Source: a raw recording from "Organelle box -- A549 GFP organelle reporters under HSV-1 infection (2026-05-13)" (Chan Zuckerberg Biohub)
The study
Live A549 human lung adenocarcinoma cells, each well carrying one of eight GFP-tagged organelle markers, are imaged either uninfected or with mCherry-tagged herpes simplex virus 1 (HSV-1) added at MOI 3.

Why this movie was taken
It is one of 16 fields filmed with this marker in infected well B3; 9 fields of uninfected well A3 are the control. The collection follows organelles, nuclei and virus signal over time; this field was not chosen for what it shows. Top left: GFP-tagged LAMP1, a lysosome marker (maximum projection, which may not span the cells' whole depth). Top right: label-free phase, one plane, reconstructed from brightfield. Bottom left: the virus's mCherry, which fills infected cells, one plane. Bottom right: Hoechst (DNA), one plane. Spinning-disk confocal, 0.352 µm per pixel. Eight frames, 3 h apart, at 0 to 21 h after virus was added; cells can move, divide or detach unseen between frames. Contrast is fixed, with gamma 0.7; the brightest parts can saturate. Bleaching, drift and focus are not corrected. Fields of one well may overlap and are not independent replicates.

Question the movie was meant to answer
Do the LAMP1 signal, cell shape, nuclei and virus mCherry change over 21 h after virus is added, and if so when and in which cells?

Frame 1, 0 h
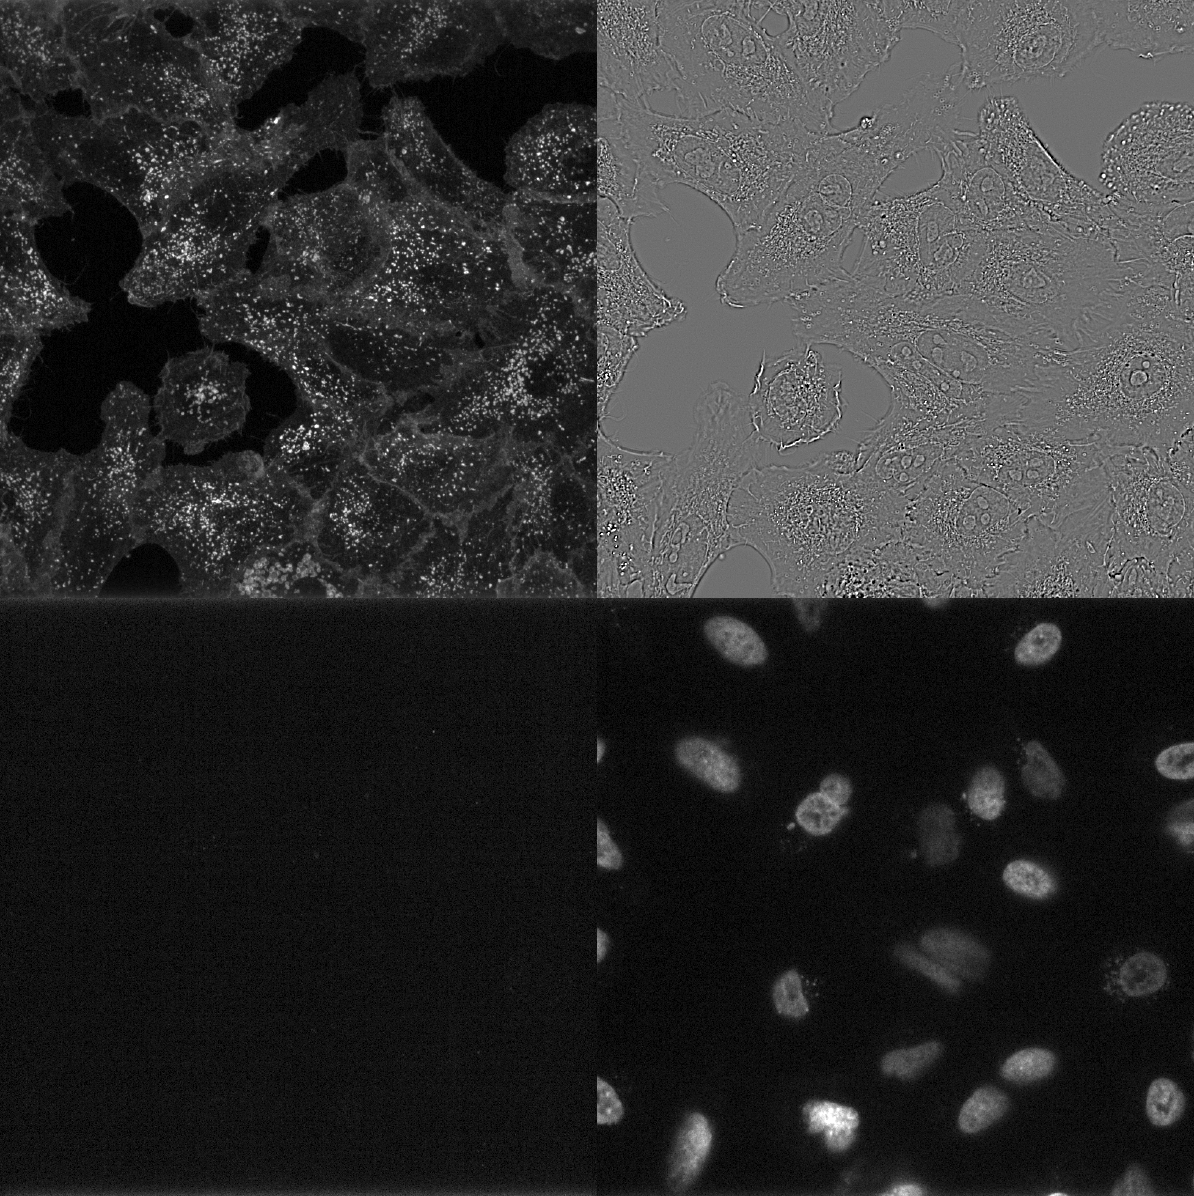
These A549 lung epithelial cells are at the uninfected-looking baseline: spread, adherent and in near-continuous contact, with a few open gaps. LAMP1 is a heavily glycosylated membrane protein of lysosomes and late endosomes, acidic compartments that digest endocytosed and autophagic cargo and move along microtubules between the nucleus and periphery. Here LAMP1 marks hundreds of separate puncta per cell, densest around the nucleus with others scattered outward. A fainter LAMP1 signal outlines cell borders and fine protrusions, probably the tagged protein that travels via, or is overexpressed at, the plasma membrane.

The cells already differ. One at the lower edge carries swollen, ring-like LAMP1 vesicles, and an isolated cell with a ruffled margin gathers its lysosomes centrally. Most nuclei are smooth ovals with clear nucleoli in phase, though one is bright and lobed. Hoechst specks beside a few nuclei could be dye trapped in lysosomes or DNA fragments.

HSV-1 delivers its genome to the nucleus, where it is transcribed and replicated. No cell shows mCherry above background, as expected before viral genes are expressed. At a nominal MOI of 3, about 95% of cells should receive infectious virus, so the test is whether lysosomes, nuclei and shape change as mCherry appears, and whether they do so cell by cell.

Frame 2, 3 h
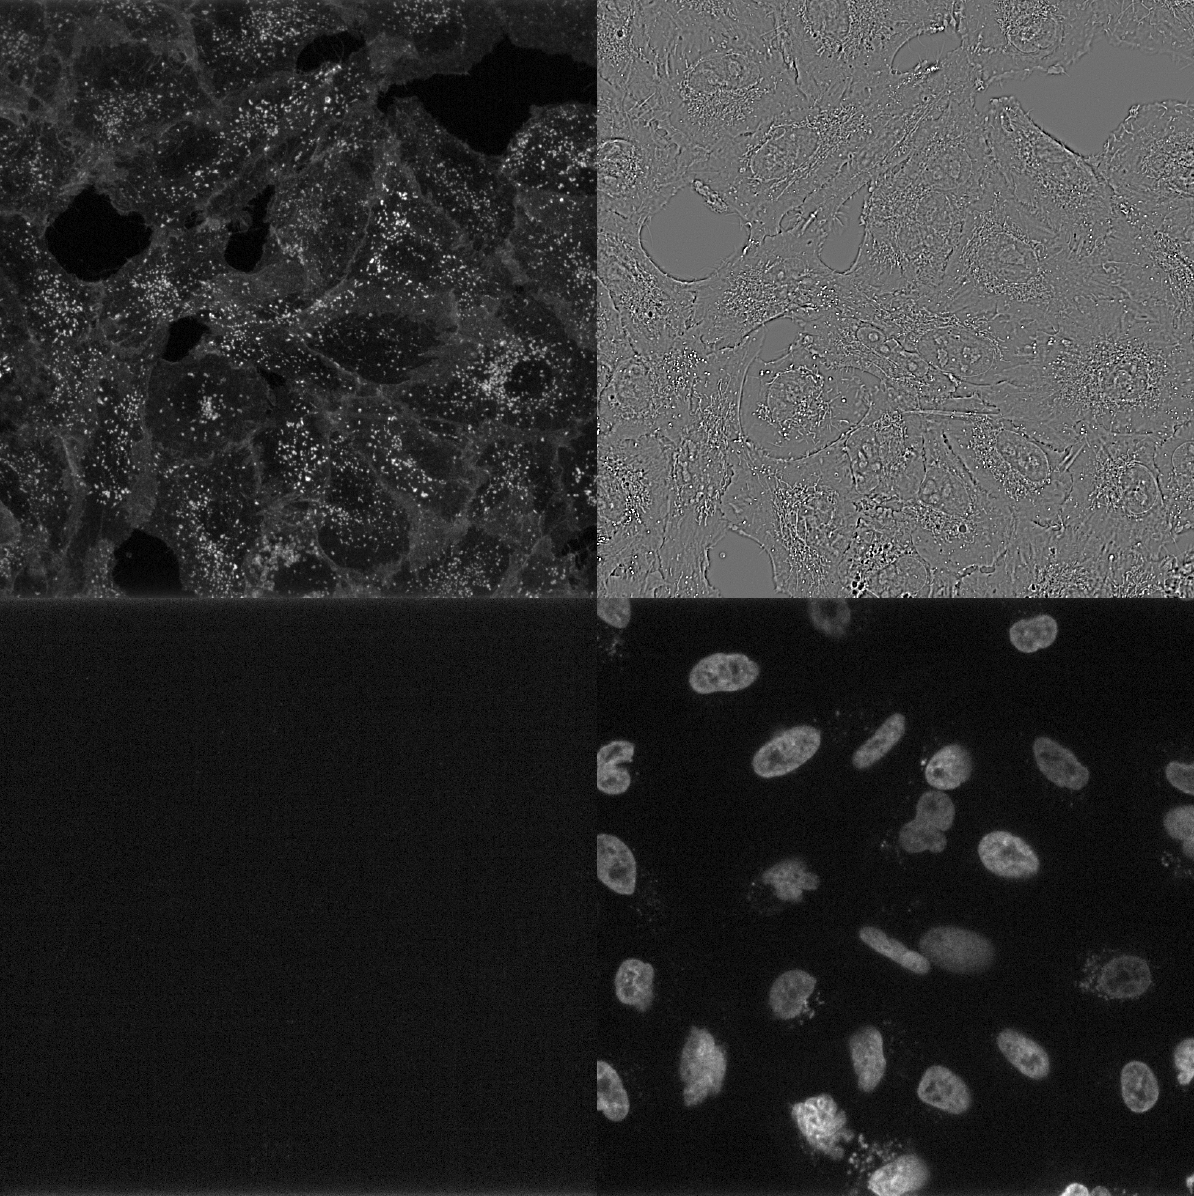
The cells are spreading and closing ranks, with no sign yet of a cytopathic effect. Neighbours have crept into the open space, splitting the large gap on the left into small holes. The formerly isolated cell has lost its ruffled margin, flattened and met its neighbours, while keeping its lysosomes clustered beside the nucleus. That looks like ordinary actin-driven spreading and migration.

LAMP1 puncta remain numerous and discrete, with no field-wide clustering or loss. mCherry is still at background, which does not exclude infection: viral genomes may already be in nuclei, with too little mCherry made and matured to detect.

Hoechst specks are more evident, and in the swollen-vesicle cell, the newly joined cell and one on the right they lie in the LAMP1-dense zones. This favours dye trapped in acidic lysosomes over DNA fragments. Several nuclei look lobed or ragged, but some did at 0 h, and movement and focus also alter outlines, so this cannot be assigned to virus.

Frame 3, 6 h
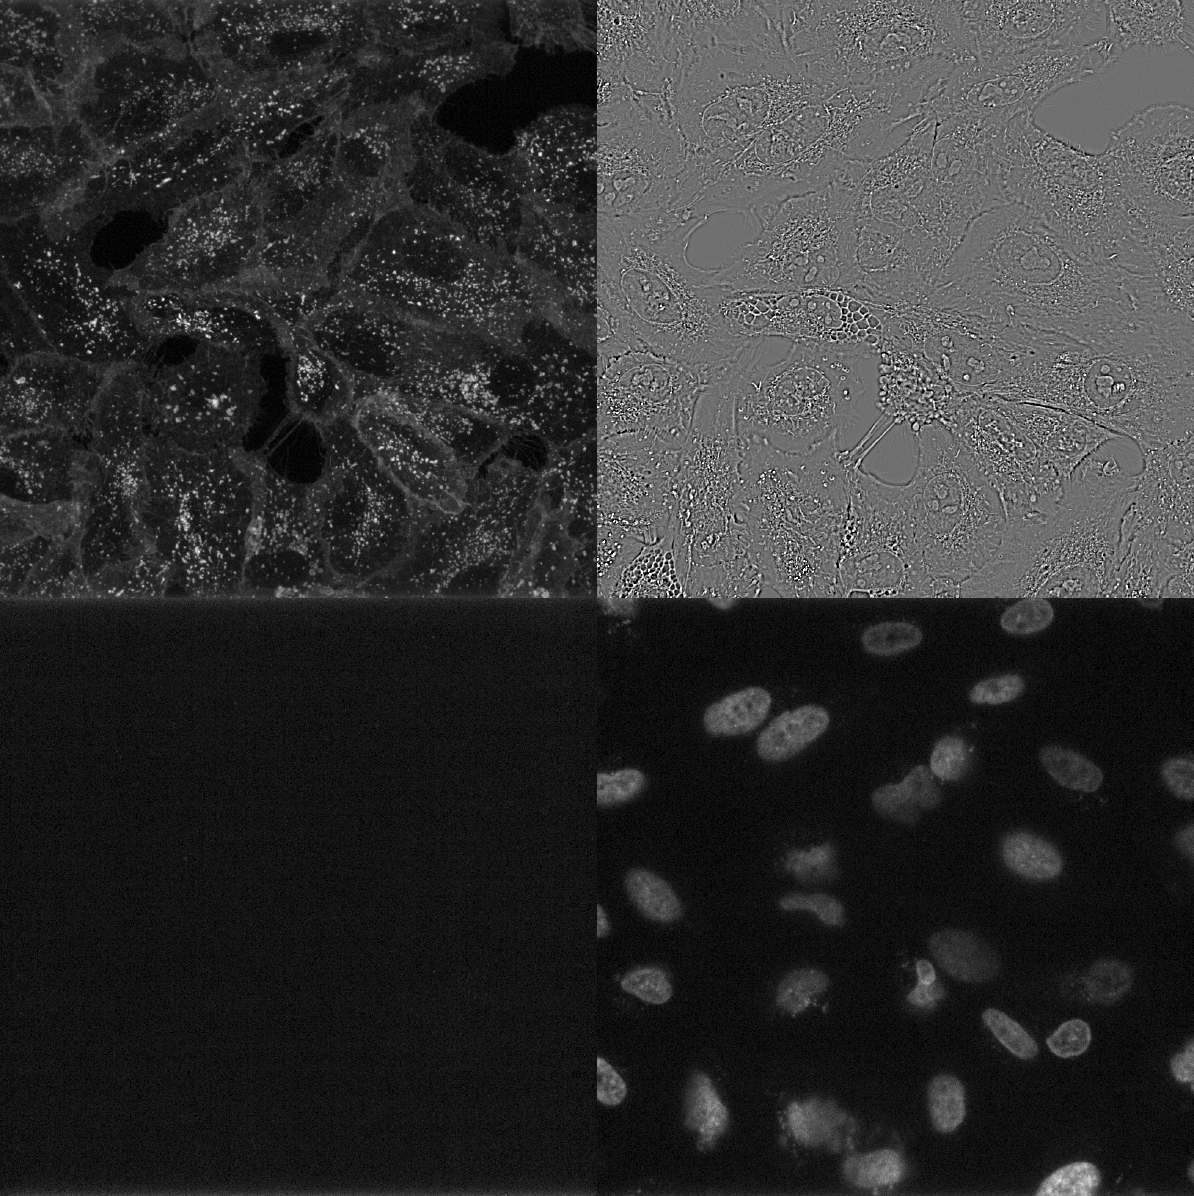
Individual cells are now breaking from the spreading monolayer, though viral mCherry is at background almost everywhere, with only a doubtful trace along the upper edge. Near the centre, an elongated cell has filled both ends with honeycomb-like vacuoles. Its LAMP1 remains mostly in puncta near the nucleus rather than clearly ringing these vacuoles, so they are probably not simply swollen lysosomes; macropinosomes or other endosomes are possible. A cell at the lower-left edge is similarly foamy.

The vacuolated cell's neighbour has contracted into a compact body with crowded LAMP1 and a small, pinched nucleus. Taut retraction fibres span the new gap, showing that it pulled back while still anchored. Early cytopathic effect, stress or early death could explain this, and without mCherry none can be assigned.

The newly joined cell's tight lysosome cluster has loosened into fewer, larger-looking puncta, perhaps through outward transport and fusion. Right of centre, three neighbouring cells, each with its own nucleus, are still divided by LAMP1-lined borders; one nucleus has a bright Hoechst rim. Elsewhere older gaps keep closing. Many nuclei look smoother, but Hoechst detail has softened across the whole field, so focus explains this better than viral chromatin remodelling.

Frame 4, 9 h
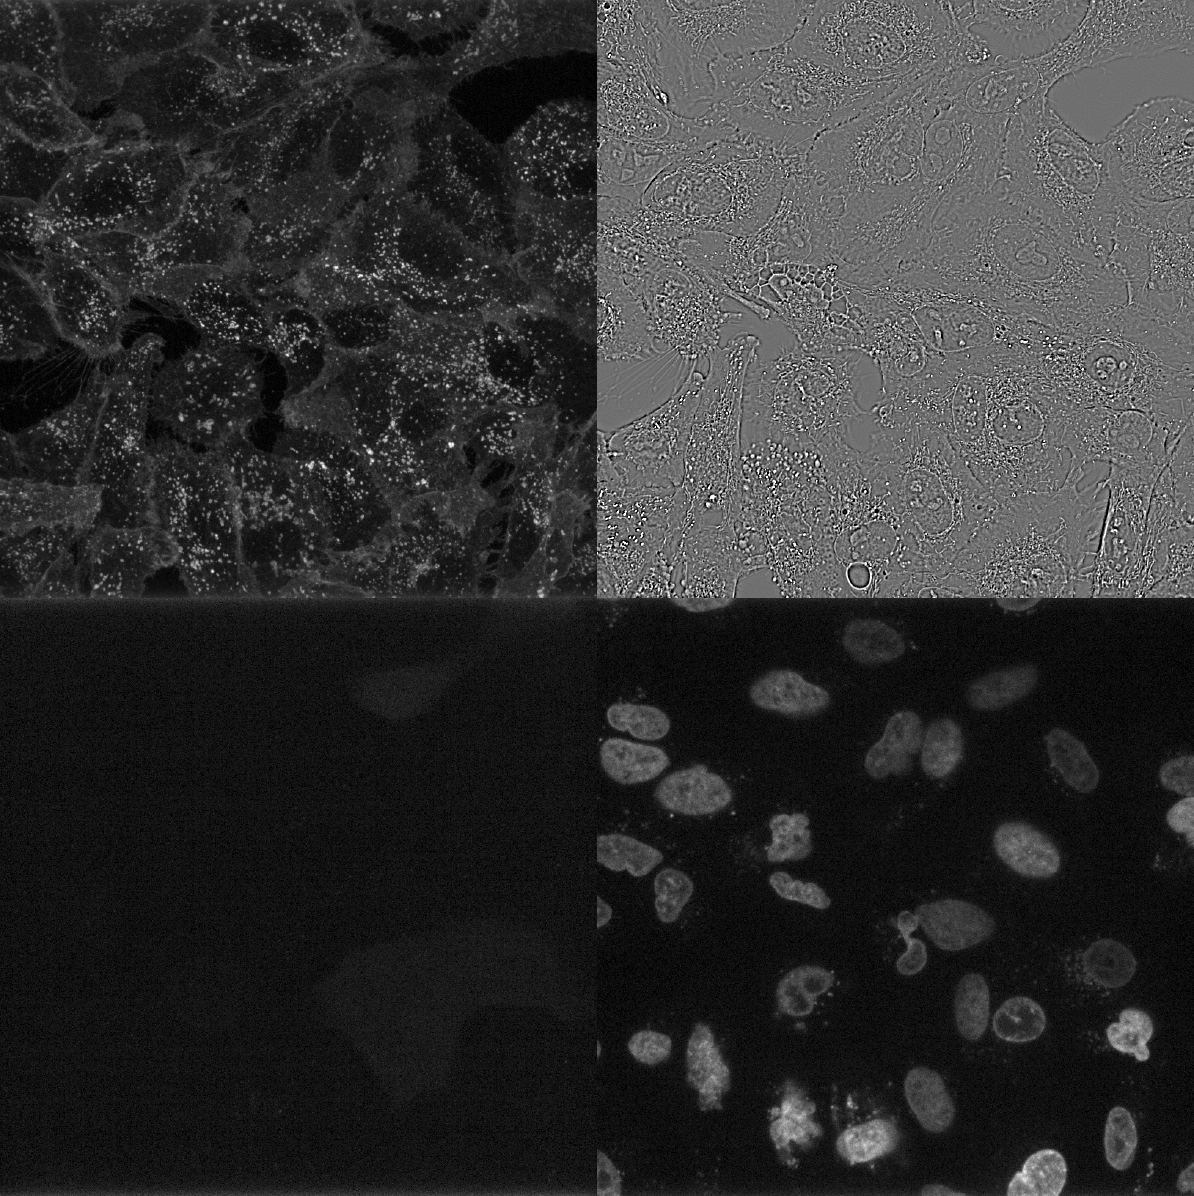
Viral gene expression has become detectable in a minority of cells. Faint mCherry fills one cell near the upper gap, reaching back toward the upper edge, and a broad territory right of centre. That territory takes in the three nuclei that lay in separately bordered cells at 6 h. mCherry is present around all of them, and the strong LAMP1-lined borders between those cells have largely gone. Merging of the three cells is therefore likely, although the step itself fell between frames and overlap of thin cells is not excluded. One nucleus there has a bright Hoechst rim, a dark interior and a few flecks. That fits host chromatin being pushed aside by viral replication compartments, though the rim was already present at 6 h. LAMP1 puncta stay dense and dispersed in this territory; the small positive area by the gap has few.

The strongest shape changes lie outside these areas. Cells on the left have pulled apart, leaving fans of retraction fibres across a new gap. The vacuolated cell remains foamy, and its nucleus is scalloped, probably indented by vacuoles. Its formerly contracted neighbour has partly respread, weakening the early-death reading, although its nucleus is now two lobes joined by a thin bridge. Undetected infection or virus-independent stress could explain these.

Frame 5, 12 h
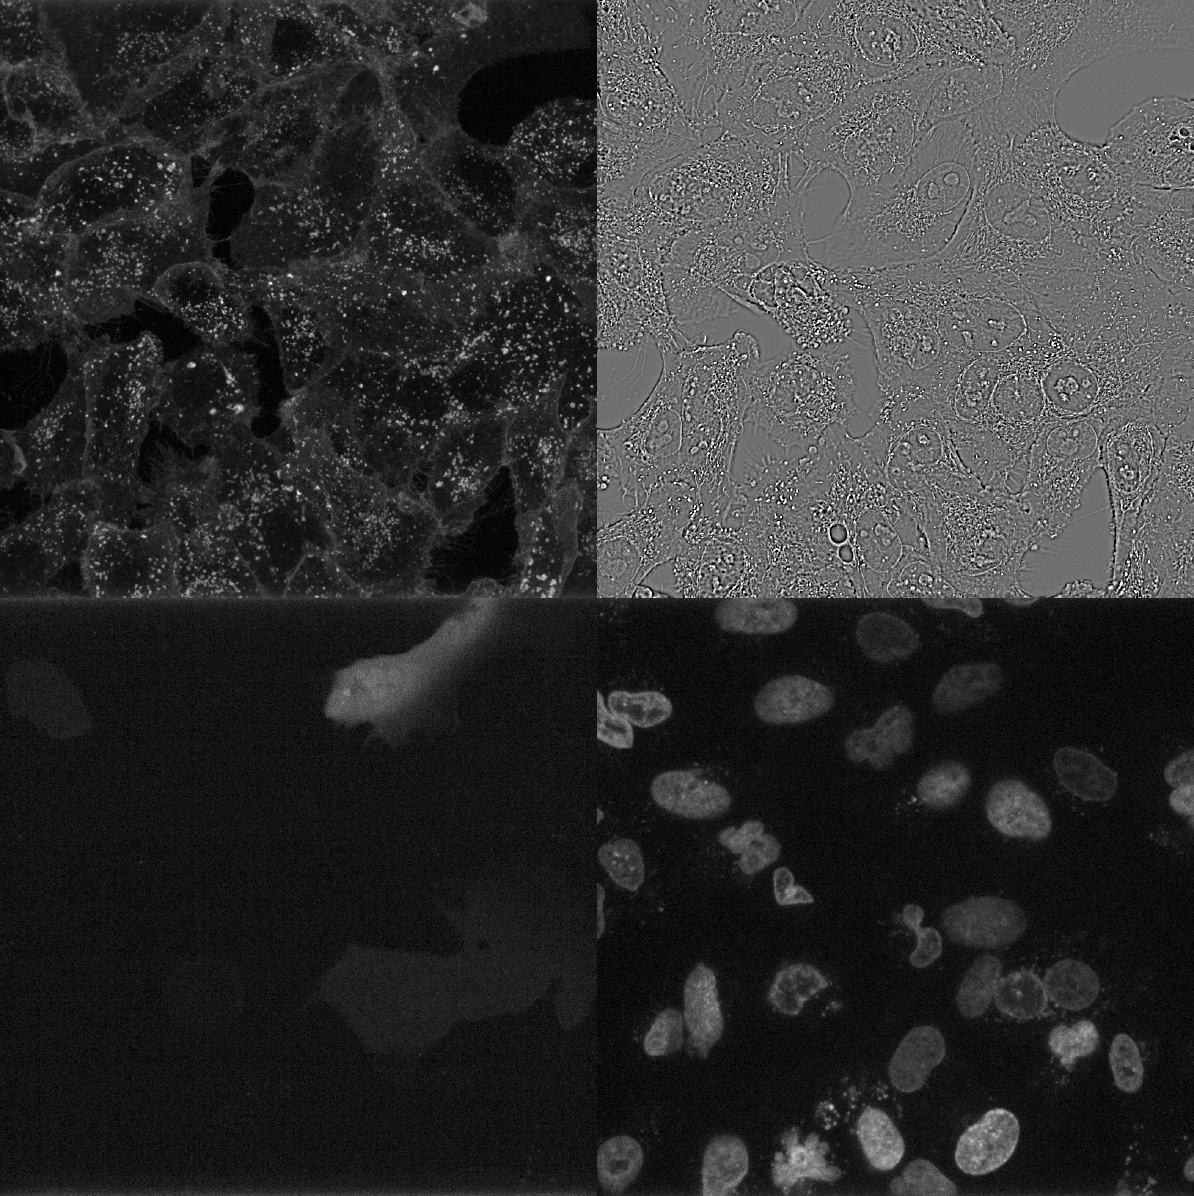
Viral gene expression is rising at very different rates from cell to cell. The mCherry-positive cell by the upper gap has brightened roughly sevenfold and is by far the brightest; its tapered body and dim, smooth nucleus remain intact. The territory right of centre has nearly doubled but stays weak. Its three nuclei have drawn together until they abut, and no LAMP1-lined border now separates them, as expected of one multinucleate cell, probably a syncytium.

A cell at the upper left has become faintly positive, and its nucleus has gained a bright Hoechst rim around dark patches, as expected if replication compartments displace host chromatin. The cell that was isolated at 0 h is now clearly, though barely, above background. Its nucleus keeps the dark voids of 9 h and is notched, and its LAMP1 is gathering from scattered puncta into a few large clumps. Lysosomes are thus being reorganised in at least one weakly positive cell, while elsewhere LAMP1 remains mostly dispersed.

The mCherry-negative vacuolated cell has contracted and folded its nucleus, squeezing its remaining vacuoles to one side rather than losing them. Gaps have opened nearby and at lower right, where stress or infection still below detection could drive retraction.

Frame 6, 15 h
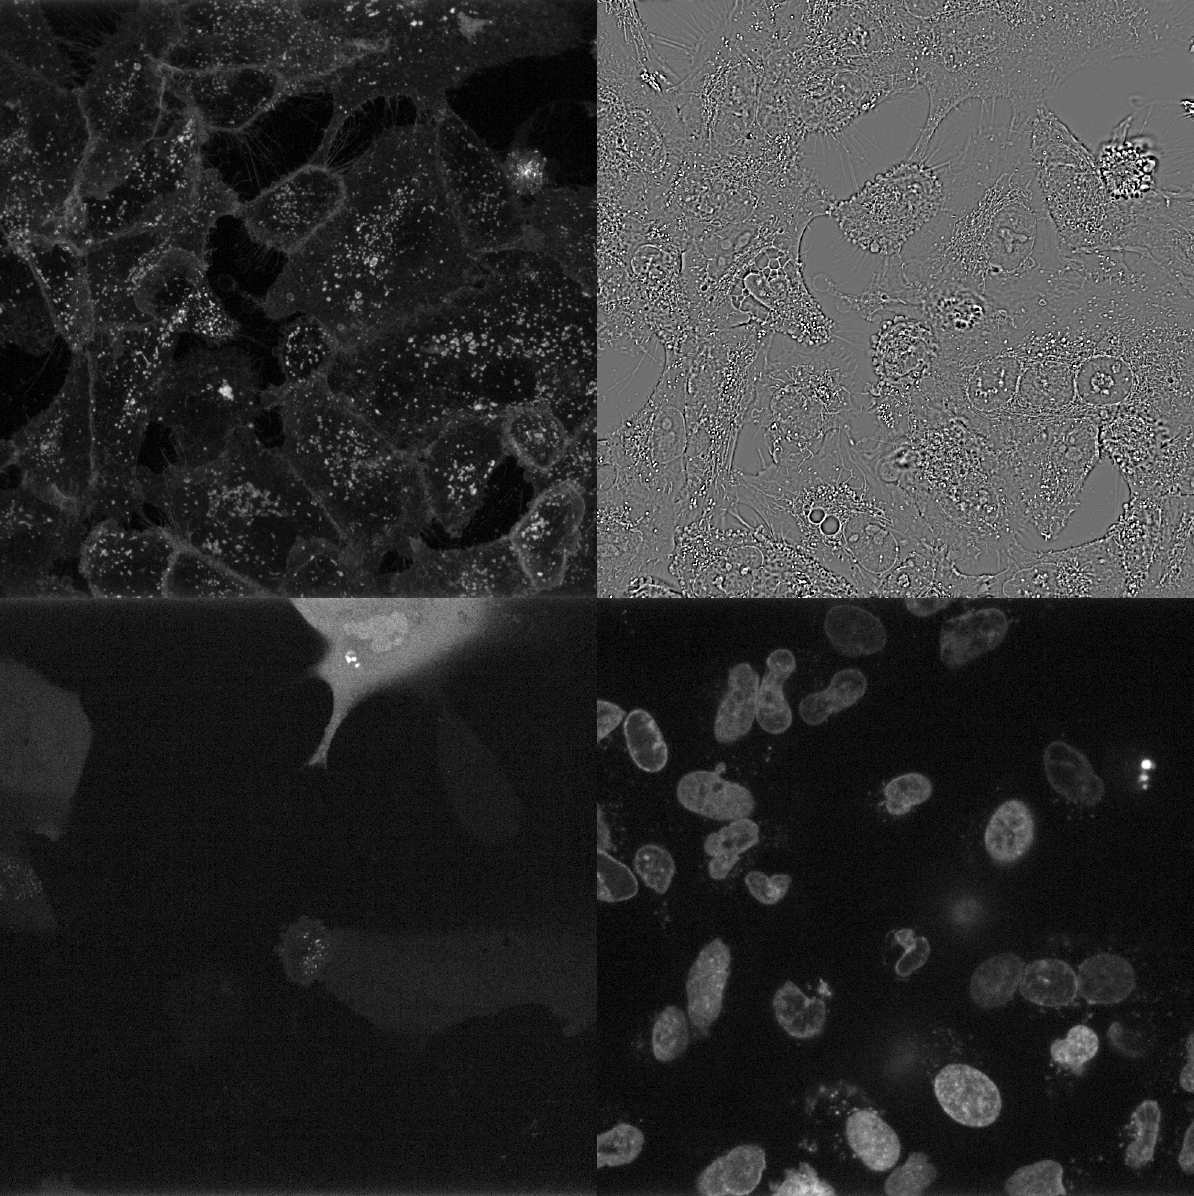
The infected cells are moving further into viral gene expression while the monolayer loosens, its open area now about 10% against 4% at 9 h. The brightest cell has broadened and trails a tapered tail. mCherry is enriched in its irregular nucleus, with intense specks beside it, possibly aggregates or acid-stable mCherry in lysosomes. mCherry has roughly tripled in the upper-left cell and appeared, partly punctate, in one below it. Both nuclei are now bright Hoechst rims around dark interiors, strengthening the case for chromatin displaced by replication compartments.

Right of centre, the three nuclei remain abutted within one nearly even mCherry territory. Its LAMP1 puncta now gather in a band along the nuclei, suggesting reorganisation rather than loss.

The once-isolated, barely positive cell has drawn most of its LAMP1 into one bright clump. Its Hoechst specks and a small mCherry spot lie at the same place, so dye and probably viral reporter are being held in those lysosomes.

The cell with the bridged nucleus has rounded up, now mCherry-positive with bright specks and a crumpled nucleus. An mCherry-negative cell at upper right shows dense Hoechst beads and collapsed LAMP1, as in apoptosis. The vacuolated cell is still negative, and its vacuoles have opened out again beside the nucleus.

